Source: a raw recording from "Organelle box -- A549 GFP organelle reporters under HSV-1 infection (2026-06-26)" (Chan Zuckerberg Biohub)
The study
Live A549 human lung adenocarcinoma cells, each well carrying one GFP-tagged organelle marker, are left uninfected or given mCherry-tagged herpes simplex virus 1 (HSV-1) at MOI 3 and imaged by spinning-disk confocal.

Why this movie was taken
It is one of 32 infected fields (wells B3, C3) with this marker; 9 uninfected fields (well A3) are the control. It was not chosen for what it shows. Top left: GFP-tagged SLC3A2, a plasma membrane marker, as a maximum projection that may miss part of the cells' depth. Top right: label-free phase reconstructed from brightfield, one plane. Bottom left: the virus's mCherry, which fills infected cells, one plane. Bottom right: Hoechst (DNA), one plane. Seven frames, at 0, 3, 6, 9, 12, 15 and 18 h after virus was added; 0.352 µm per pixel. Cells can move, divide or detach unseen between frames. Fluorescence has gamma 0.7 and fixed contrast, so the brightest parts can saturate; bleaching, drift and focus are uncorrected. Fields of one well may overlap and are not independent replicates.
Question the movie can be used to ask: do the membrane marker, cell shape, viral mCherry and DNA stain change over 18 h after virus is added, and if so when and in which cells?

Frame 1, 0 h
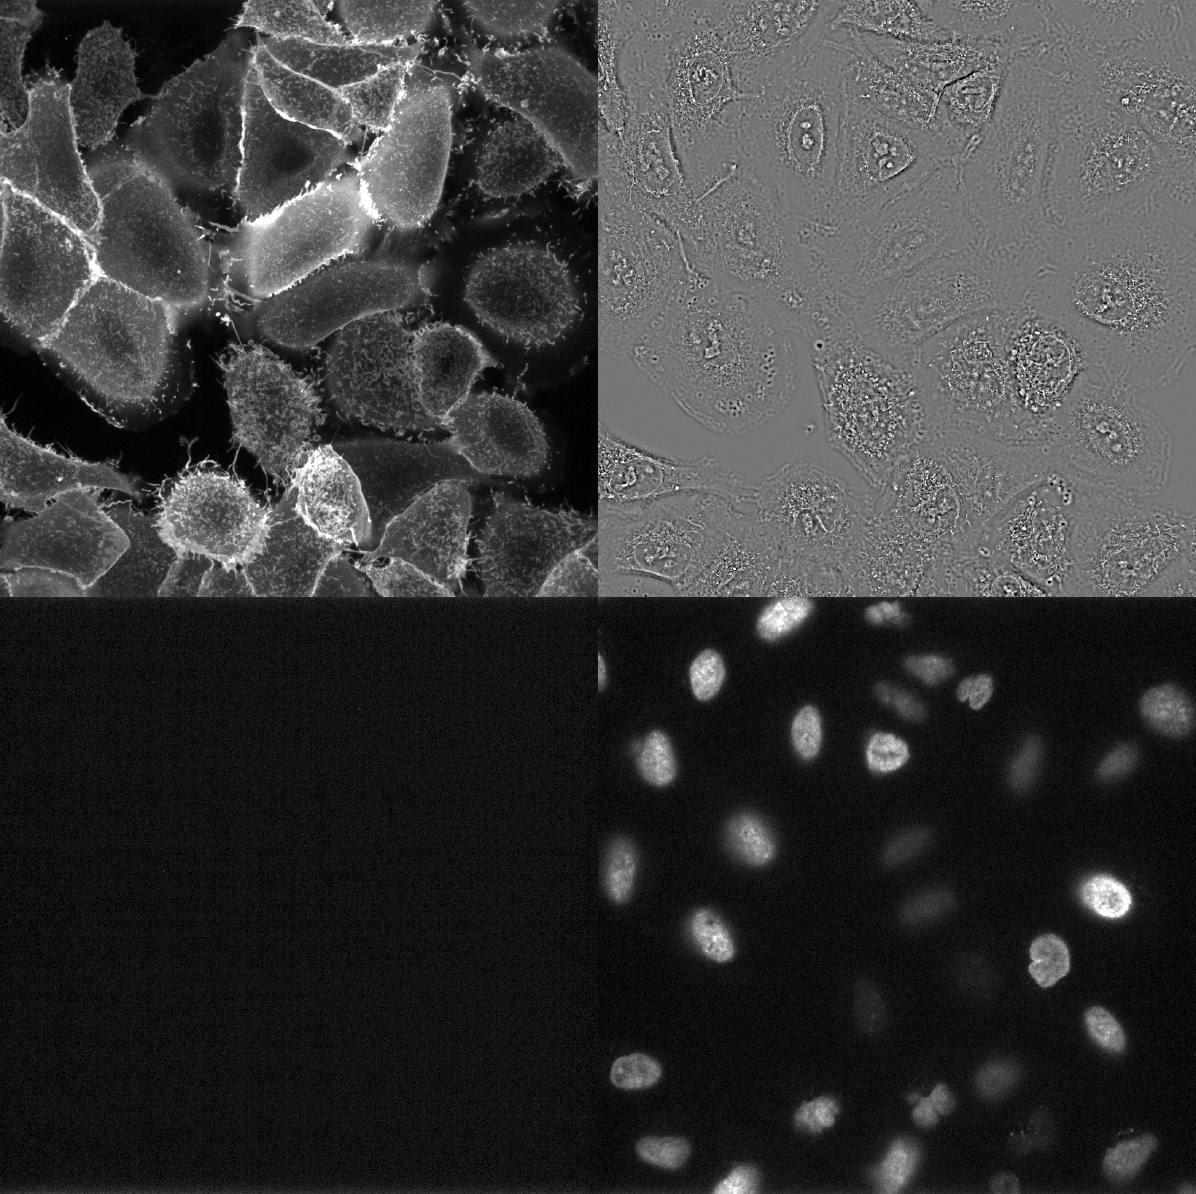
These A549 cells form a subconfluent epithelial sheet whose plasma membrane is marked by GFP-tagged SLC3A2 (CD98hc), the single-pass glycoprotein that carries amino-acid exchangers such as LAT1 to the surface and associates with β1 integrins. HSV-1 is known from other work to fuse with the cell membrane or enter by endocytosis, release its genome into the nucleus, replicate there in compartments that push host chromatin aside, and remodel actin, adhesion and membrane traffic. The experiment asks whether and when the surface, the cell's shape and its DNA change as viral mCherry builds up.

At 0 h the cells show no detectable infection: mCherry is at background everywhere, as expected before viral genes have been expressed, so this cannot tell us which cells have taken up virus. SLC3A2 outlines continuous cell–cell borders and covers short, microvillus-like projections on upper surfaces, while longer, filopodium- or retraction-fibre-like processes reach into the gaps. Two cells low in the field carry especially dense, bright projections, and marker level varies widely, probably from uneven expression and cell height. Most nuclei are smooth ovals with textured chromatin, and phase shows nucleoli in several. A few nuclei are already lobed or indented, so that shape alone cannot later be blamed on virus; dim nuclei may simply lie out of plane.

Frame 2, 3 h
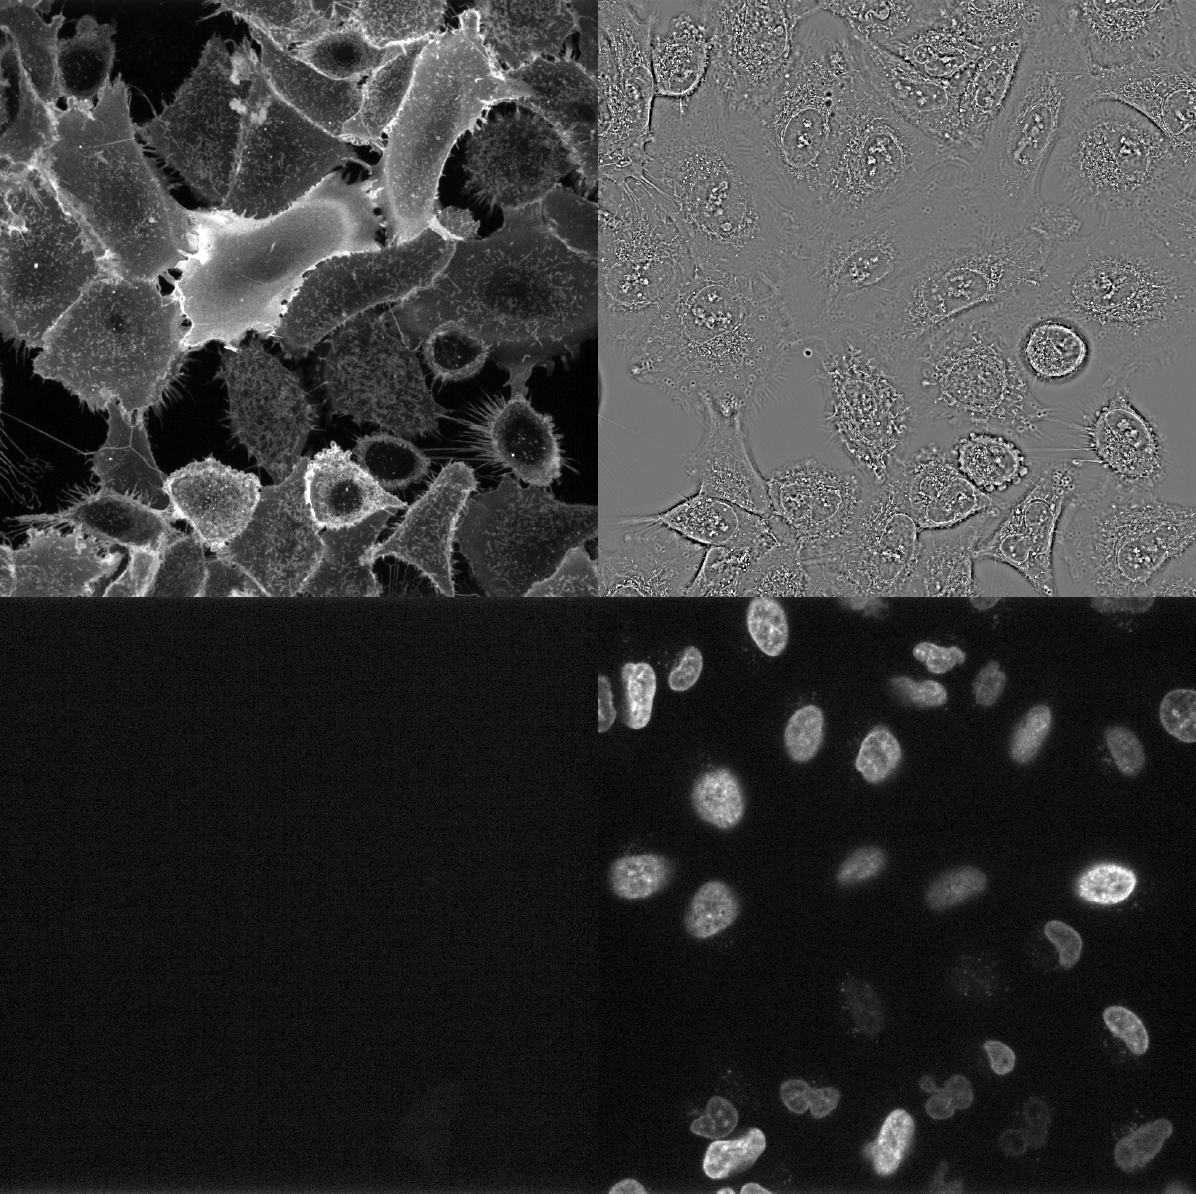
Several cells are pulling in and rounding up by 3 h, while others stay flat or spread. Right of centre, two cells contract into compact, phase-dark-edged bodies and another withdraws, leaving long, straight SLC3A2-coated retraction fibres still anchored to the dish. Their nuclei are not condensed, so this is not mitotic rounding. The loss is still local: SLC3A2 covers about 87% of the field, as at 0 h. Early infection could drive the retraction by altering actomyosin and adhesion, but the handling of virus addition or ordinary migration could too. Uninfected fields gain cover over the same 3 h, so spreading is what these cells otherwise do.

The strongly marked central cell looks broader and flatter, with gaps and fine membrane bridges along its border. Part of that is probably depth: at 0 h the thin skirts around many cells lay blurred below the projection and are now sharp, so true spreading cannot be separated from it. The dark centres of the taller cells fit the same lower depth, their tops being missed, so they do not show SLC3A2 loss.

mCherry is just above background in one triangular cell near the bottom, probably the first detectable viral expression. The rounded cells lack it, so rounding does not yet track the reporter. Their nuclei are intact, some small and bean-shaped, with no clear chromatin margination.

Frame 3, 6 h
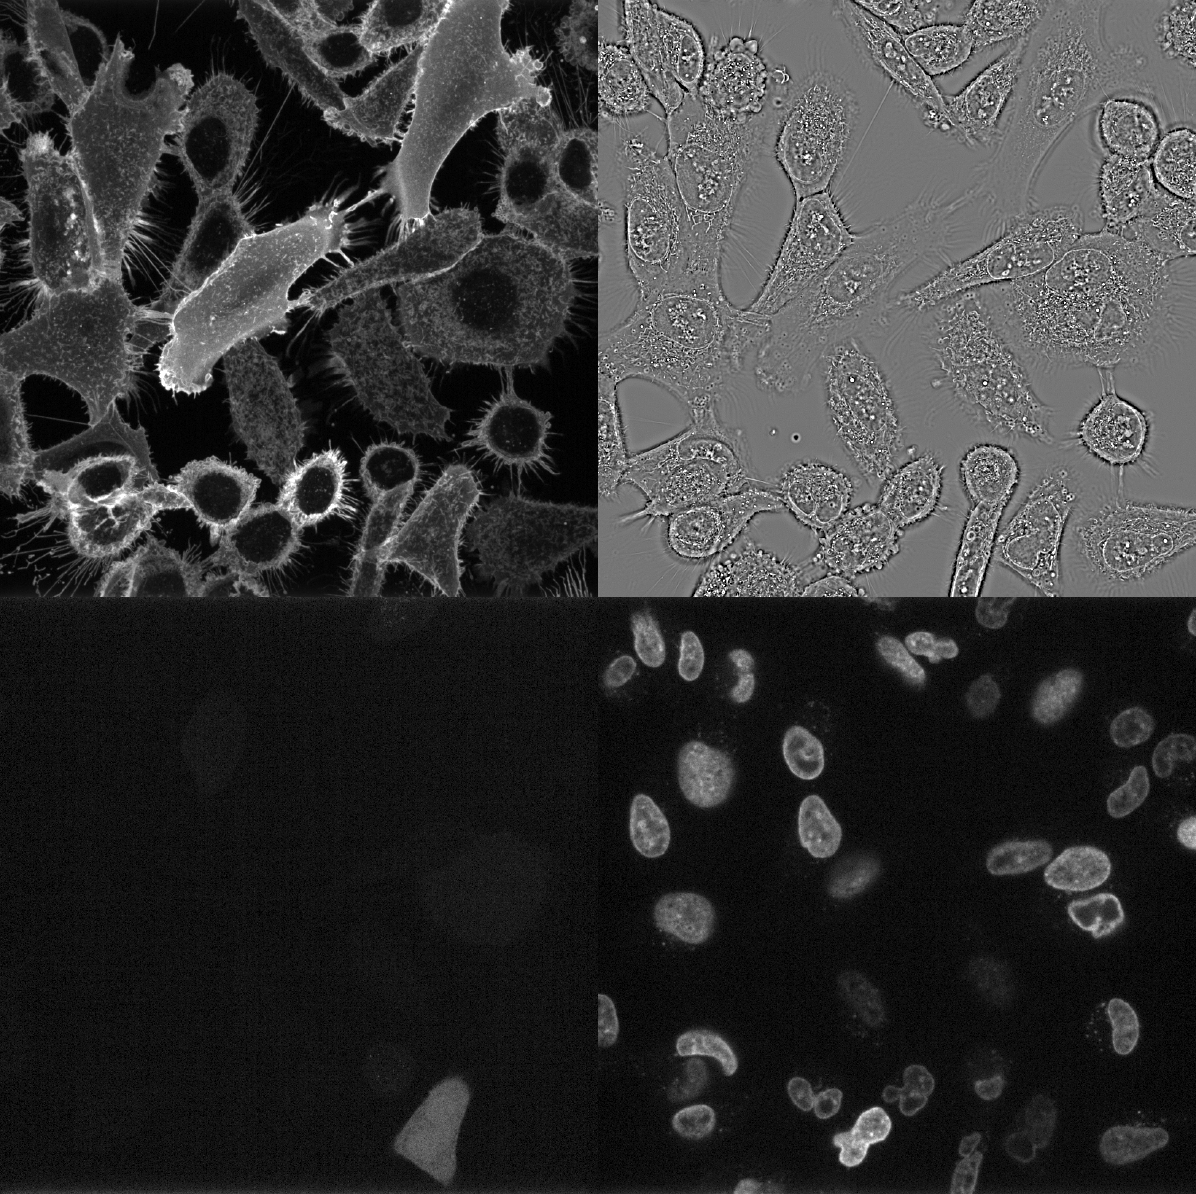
The sheet is coming apart as most cells lose spread area by 6 h, and this outpaces the viral reporter. Neighbours pull away from one another, leaving wide gaps lined with SLC3A2-coated retraction fibres, and marked cover falls from about 87% to 74% of the field. The uninfected fields do the opposite and fill in over the same hours, which ties the retraction to the infected wells. The central bright cell narrows too and stays tethered by thin strands. Adhesions seem to hold at points while the cell edge contracts, probably through altered actomyosin and adhesion turnover.

mCherry has risen strongly in the triangular cell, confirming its early expression, yet that cell keeps its shape. Faint signal now appears in a few others, including the large spread cell right of centre and an elongated cell at upper left. Many compact cells still lack it, so rounding can precede detectable reporter.

Several nuclei now show brighter rims and dark interiors, consistent with replication compartments displacing chromatin, though rounding and focus could contribute. The compact neighbour of the large cell has gone, together with its SLC3A2 outline, and the large cell now holds a second, strongly rimmed nucleus close to that place. Two separate cells stood here at 3 h, so failed division does not explain it. Cell fusion is the likelier reading; engulfment or one cell lying over the other is not excluded.

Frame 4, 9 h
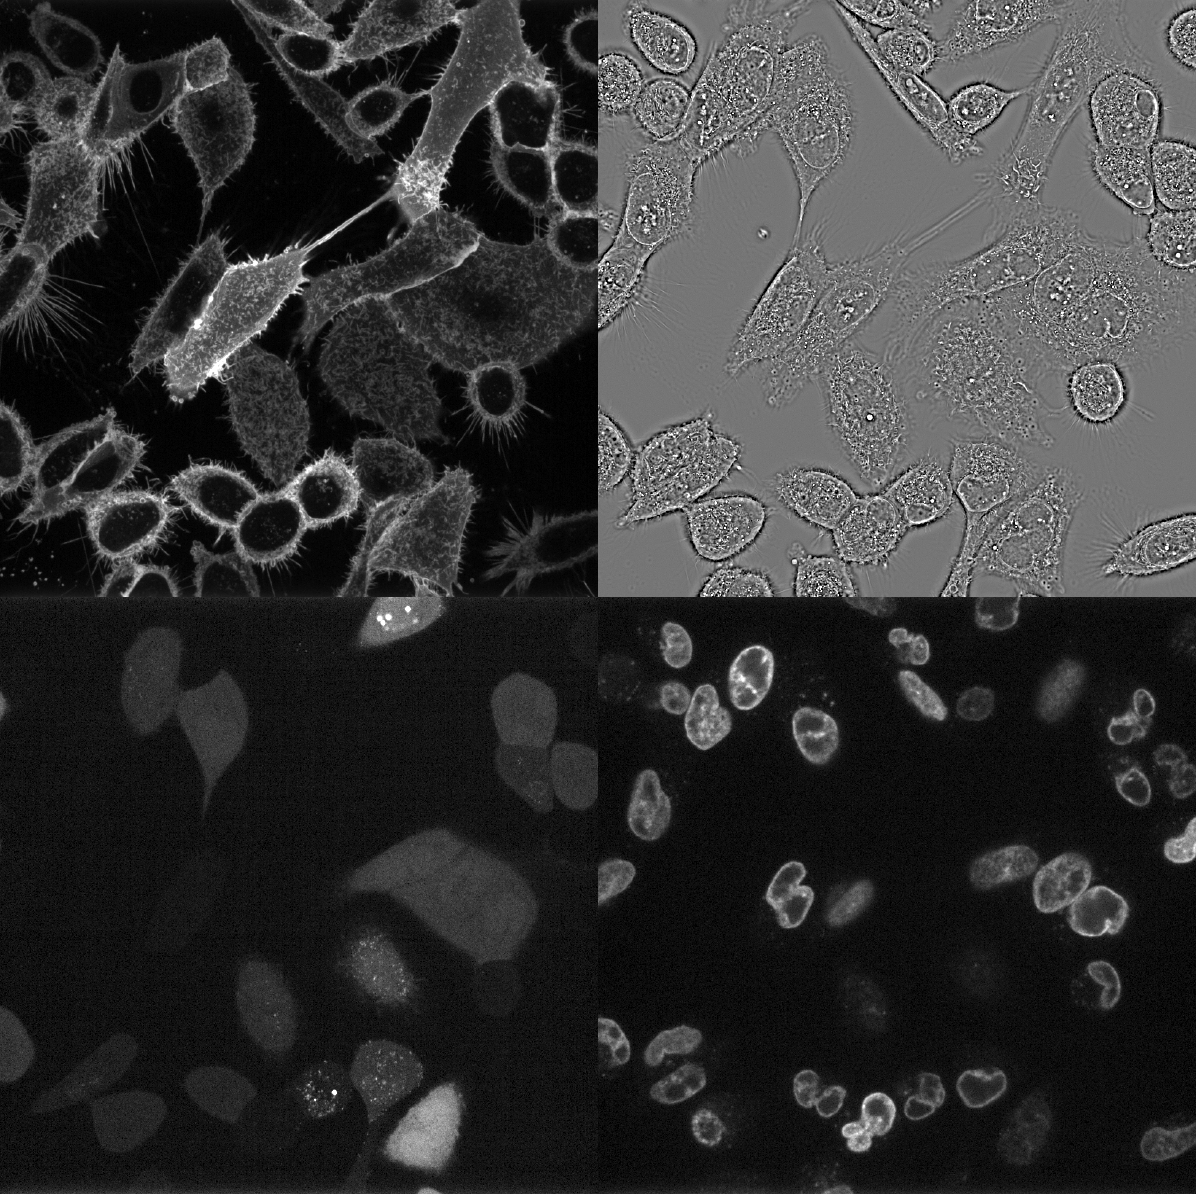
Viral gene expression has now spread through much of the field between 6 and 9 h, with cells switching on at different times and levels. mCherry rises in the two upper-left cells, the upper-right rounded cluster and several lower cells, and the triangular cell brightens further. Some cells also hold mCherry puncta, of unknown identity; a flat cell bordering the large one is already densely granular. Retraction continues, with marked cover falling from about 74% to 59%.

Chromatin now tracks the reporter better than shape does: several positive cells have bright nuclear rims and cleared interiors, consistent with expanding replication compartments, while the strongly marked central cell stays reporter-negative with evenly textured chromatin. Positive cells may be rounded or flat, and one rounded cell in the lower row is barely above background.

The large flat cell fills evenly with mCherry around both of its nuclei, and no SLC3A2 border runs between them, which supports a shared cytoplasm. Its elongated neighbour is a separate cell: an SLC3A2 border persists and its mCherry is about a quarter brighter. SLC3A2 now covers the large cell's formerly dark centre, supporting the depth explanation. The central cell's surface grows more, longer microvillus-like projections without mCherry, so this remodelling need not require detectable reporter.

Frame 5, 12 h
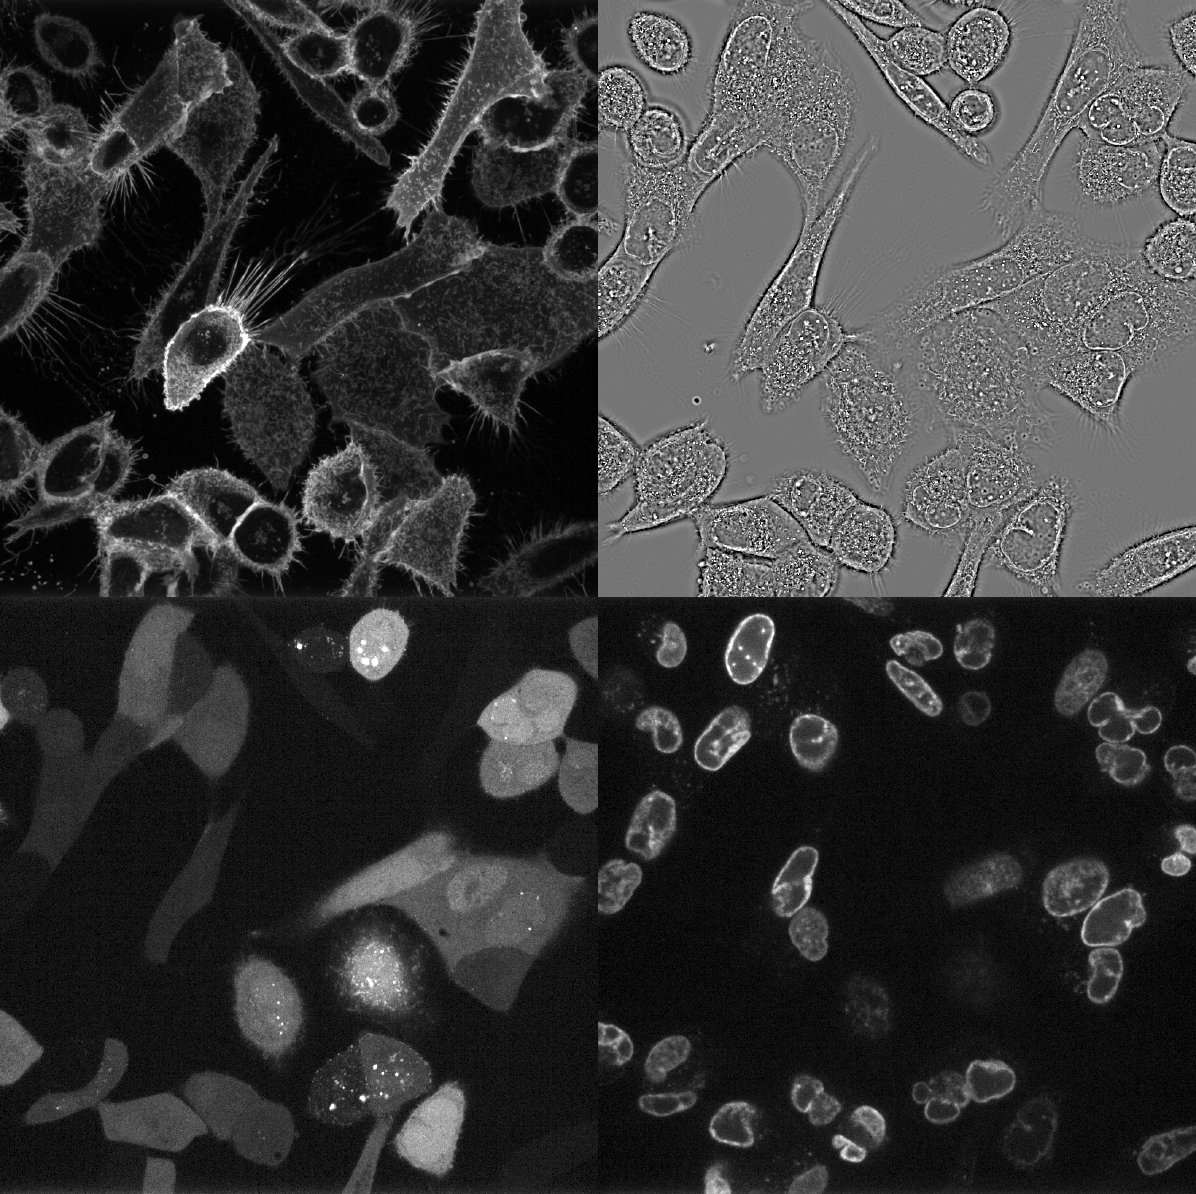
Viral expression deepens across the field between 9 and 12 h, and nuclear remodelling advances with it. mCherry rises in most positive cells, including the upper-right cluster and the granular flat cell, now among the brightest, and appears in several left-hand cells. A first faint signal also reaches the spindle cell near the top, the spread, elongated cell at upper right and a cell at lower right, so new onsets continue. In the bright upper-left cell, chromatin is reduced to a sharp rim with a few condensed spots around a large cleared interior, consistent with replication compartments filling the nucleus.

Shape still follows its own course. The strongly marked central cell lets go of its long tether and contracts into a compact body with a fan of retraction fibres, yet it stays mCherry-negative with textured chromatin. The rounded cell beside the large flat cell instead respreads into a triangle while its faint mCherry strengthens, so rounding there was reversible and was not death. The large cell keeps two nuclei in one evenly filled cytoplasm, as expected if two cells had fused.

SLC3A2 persists at the surface of strongly positive cells, but patches of it now also lie over the dark centres of several lower cells, probably membrane taken inside. Uninfected cells do not show comparable patches.

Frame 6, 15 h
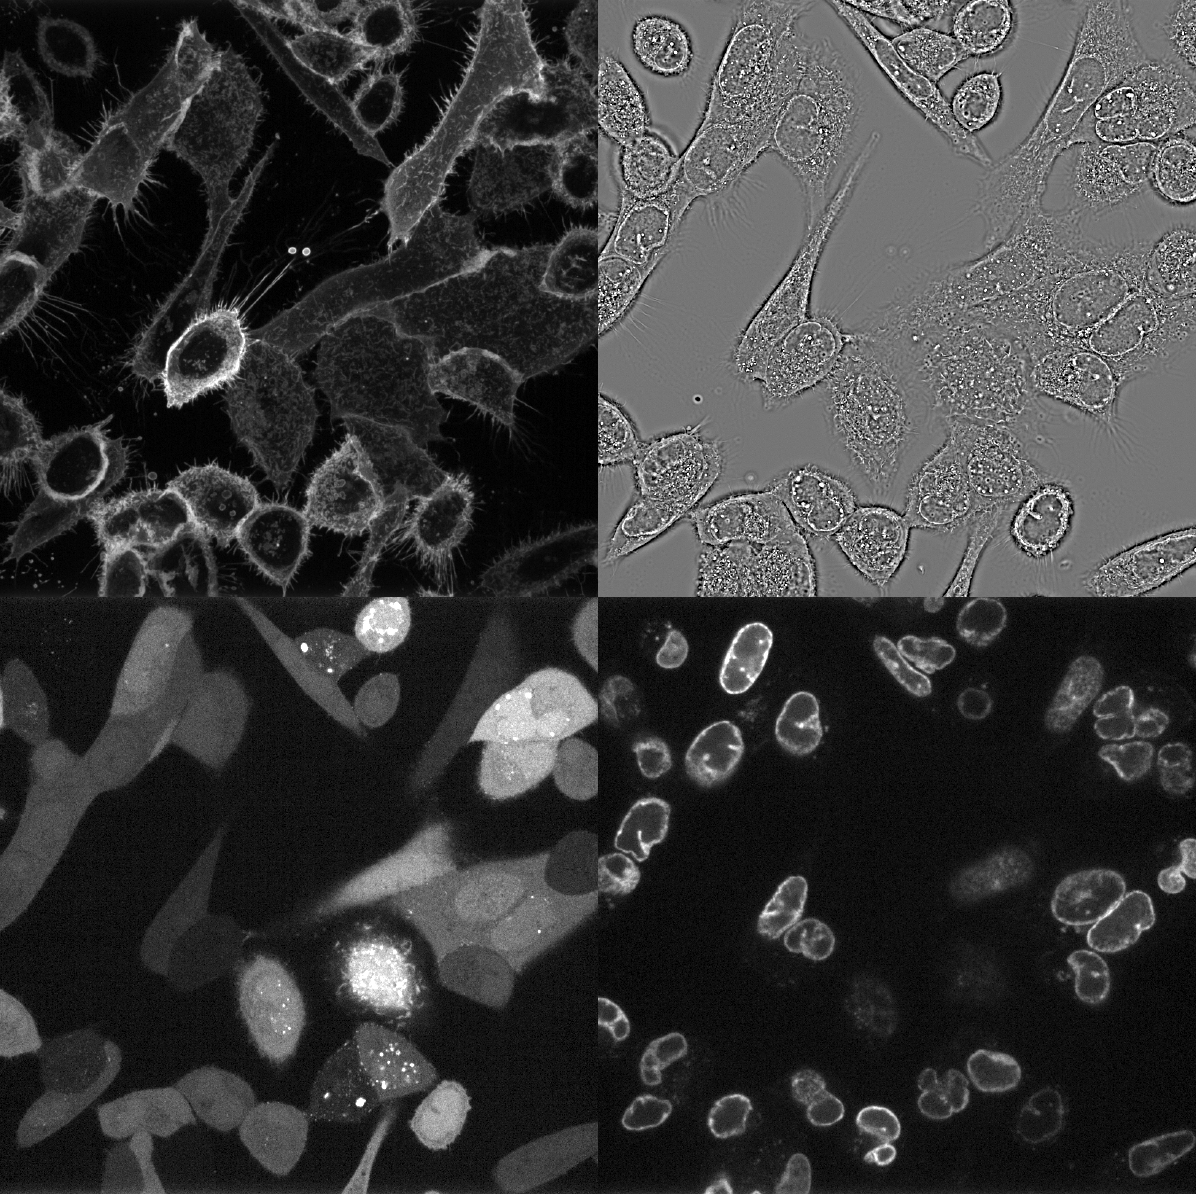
Infection now reaches two of the last cells between 12 and 15 h. The strongly marked central cell gains faint mCherry, and its textured chromatin resolves into rims around cleared compartments. Reporter onset and chromatin displacement thus fall within one interval there, as expected if viral genome replication is under way. This cell can no longer stand in as uninfected: its earlier contraction may have come before detectable reporter, though that does not prove the virus caused it. A rounded cell at lower left also turns positive. The elongated upper-right cell, barely detectable at 12 h, brightens clearly while its chromatin is still textured and its shape stays spread, so expression can precede both changes.

In the left-hand cells mCherry rises and nuclei clear further, some looking larger with folded rims. The strongly positive triangular cell near the bottom, probably the first expresser, finally contracts into a compact body ringed by retraction fibres, hours after its reporter rose. It keeps SLC3A2, mCherry and a nucleus, so this is retraction without evident lysis.

In several lower cells SLC3A2 now outlines ring-shaped bodies about 3 µm across, like swollen vesicles of internalised surface membrane, though folds of the upper surface could look similar.

